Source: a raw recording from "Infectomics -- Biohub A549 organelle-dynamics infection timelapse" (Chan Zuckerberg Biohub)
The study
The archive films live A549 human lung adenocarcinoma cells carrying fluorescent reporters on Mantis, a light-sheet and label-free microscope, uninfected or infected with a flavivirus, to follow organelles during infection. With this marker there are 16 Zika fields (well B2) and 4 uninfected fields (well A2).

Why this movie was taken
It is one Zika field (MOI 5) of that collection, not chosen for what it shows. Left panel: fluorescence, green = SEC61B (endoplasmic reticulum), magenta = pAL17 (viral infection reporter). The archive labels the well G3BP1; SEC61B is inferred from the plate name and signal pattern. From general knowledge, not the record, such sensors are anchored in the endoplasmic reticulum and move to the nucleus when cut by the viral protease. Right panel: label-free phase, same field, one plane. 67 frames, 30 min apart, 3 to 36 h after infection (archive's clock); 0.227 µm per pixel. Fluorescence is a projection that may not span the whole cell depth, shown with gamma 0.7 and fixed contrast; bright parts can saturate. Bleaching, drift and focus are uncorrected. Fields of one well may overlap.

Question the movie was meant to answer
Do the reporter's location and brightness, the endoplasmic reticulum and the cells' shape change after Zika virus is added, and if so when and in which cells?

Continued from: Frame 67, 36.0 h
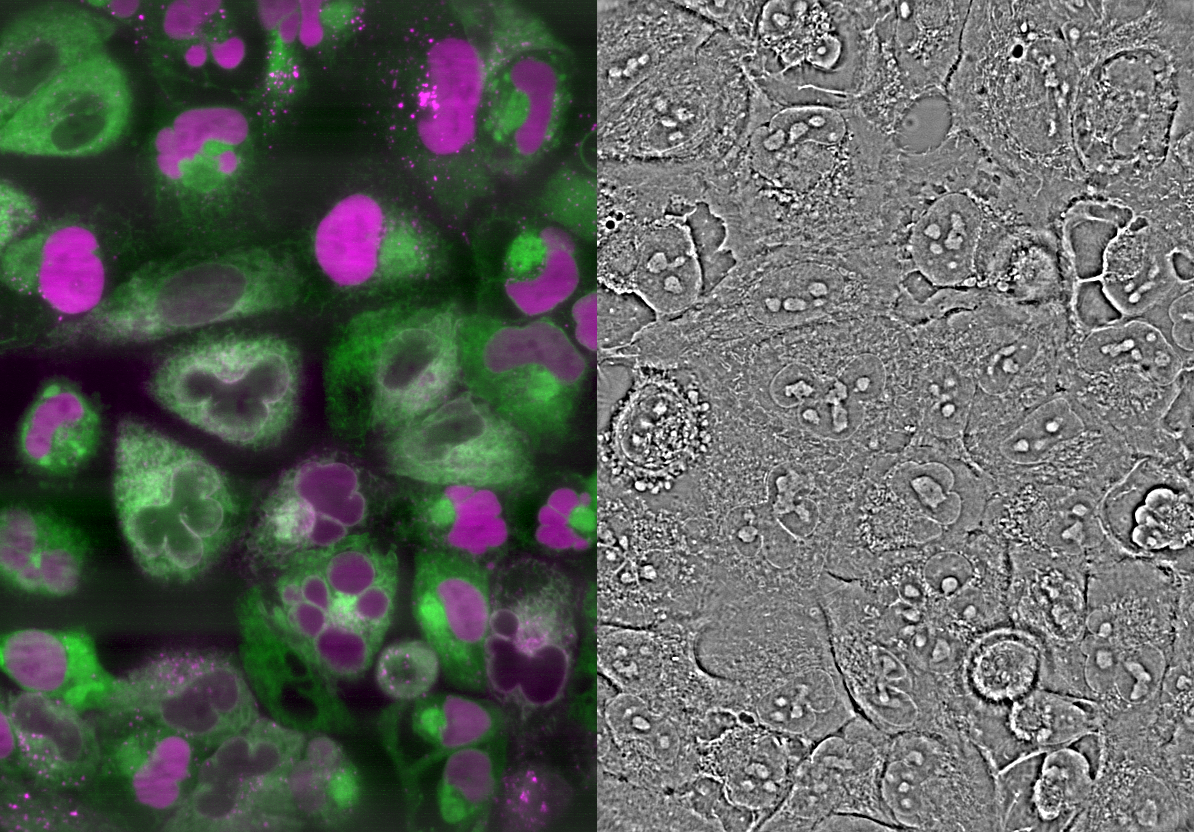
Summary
Zika translates its polyprotein at the ER, where viral NS2B-NS3 and host enzymes cut it. pAL17 probably reports that protease by leaving the ER for the nucleus, while SEC61B marks the ER and nuclear envelope. From 3 to about 15 h, the A549 cells mainly migrated, contracted, respread and divided; pAL17 stayed in puncta or at weak, variable nuclear levels. The first convincing nuclear rise came at 16 h, in the upper-left cell; others followed by 21 h, and many nuclei were filled by 24–27 h. SEC61B often condensed beside or within the hollow of these nuclei, as expected if the ER gathers into viral replication regions; in other cells Zika draws ER into large perinuclear compartments (PMC10754076). Division continued: a pAL17-rich cell divided at 21.5–22.5 h and its daughters' nuclei refilled by 23–24 h, and another divided at about 33 h. The multinucleated cell below centre responded only from about 32 h, while two multilobed cells stayed largely dark. Gaps beside pAL17-rich cells from 33 h may be early cytopathic injury.

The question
Yes for the reporter, partly for the ER, and not clearly for shape. Strongly pAL17-filled nuclei were absent through 15 h, then numbered about one at 17 h, seven at 27 h and twelve at 31 h. Another infected field of the same well followed, with its first at about 23 h, and two uninfected fields had none at any time sampled. The rise came cell by cell, including below the upper gap, at the upper left, in lobed cells and late in the multinucleated cell. The ER changed in many, not all, of these cells, as juxtanuclear SEC61B patches: from about 13–14 h in two left-edge sisters, and more widely by 21.5 h. Two dispersed again, at about 28–29 h and 35.5 h. The uninfected fields lack such compact patches beside intact nuclei at late times. Shape changed throughout, and lobed nuclei, contraction, bleb fringes and occasional death also occur uninfected, so only the late gaps are plausible viral effects. Cleavage and infection were not assayed directly, and fields of one well are not independent.

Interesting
1. Cells with nuclear pAL17 still divided, and their daughters quickly refilled their nuclei, but mitosis varied: about 1 h in one cell, 2 to 2.5 h in two others, while a fourth rounded and never respread. Protease activity may not block mitosis but could slow its exit. I am confident about the divisions, and have low confidence in a viral delay. Test with a chromatin marker, a cleavage-resistant reporter and mitotic timing in infected and uninfected cells.

2. SEC61B condensed before nuclear pAL17 rose in the multinucleated cell (29.5 h, then about 32 h) and in the upper left-edge sister (13–14 h, then about 17.5 h). ER remodelling may precede detectable cleavage, or the ER may simply crowd around the centrosome: an uninfected multinucleated cell also gathered SEC61B between its nuclei. Confidence is low. Test with double-stranded RNA, NS3 and centrosome staining, with and without a protease inhibitor.

3. Multilobed nuclei were present at 3 h, and some formed after division, including in an uninfected cell; one pair of daughters merged at 16.5 h. Chromosome missegregation and failed cytokinesis could both contribute, independently of Zika. I am confident about the shapes and their independence from infection, less about the mechanism. Test with histone and membrane markers in parental and reporter cells.

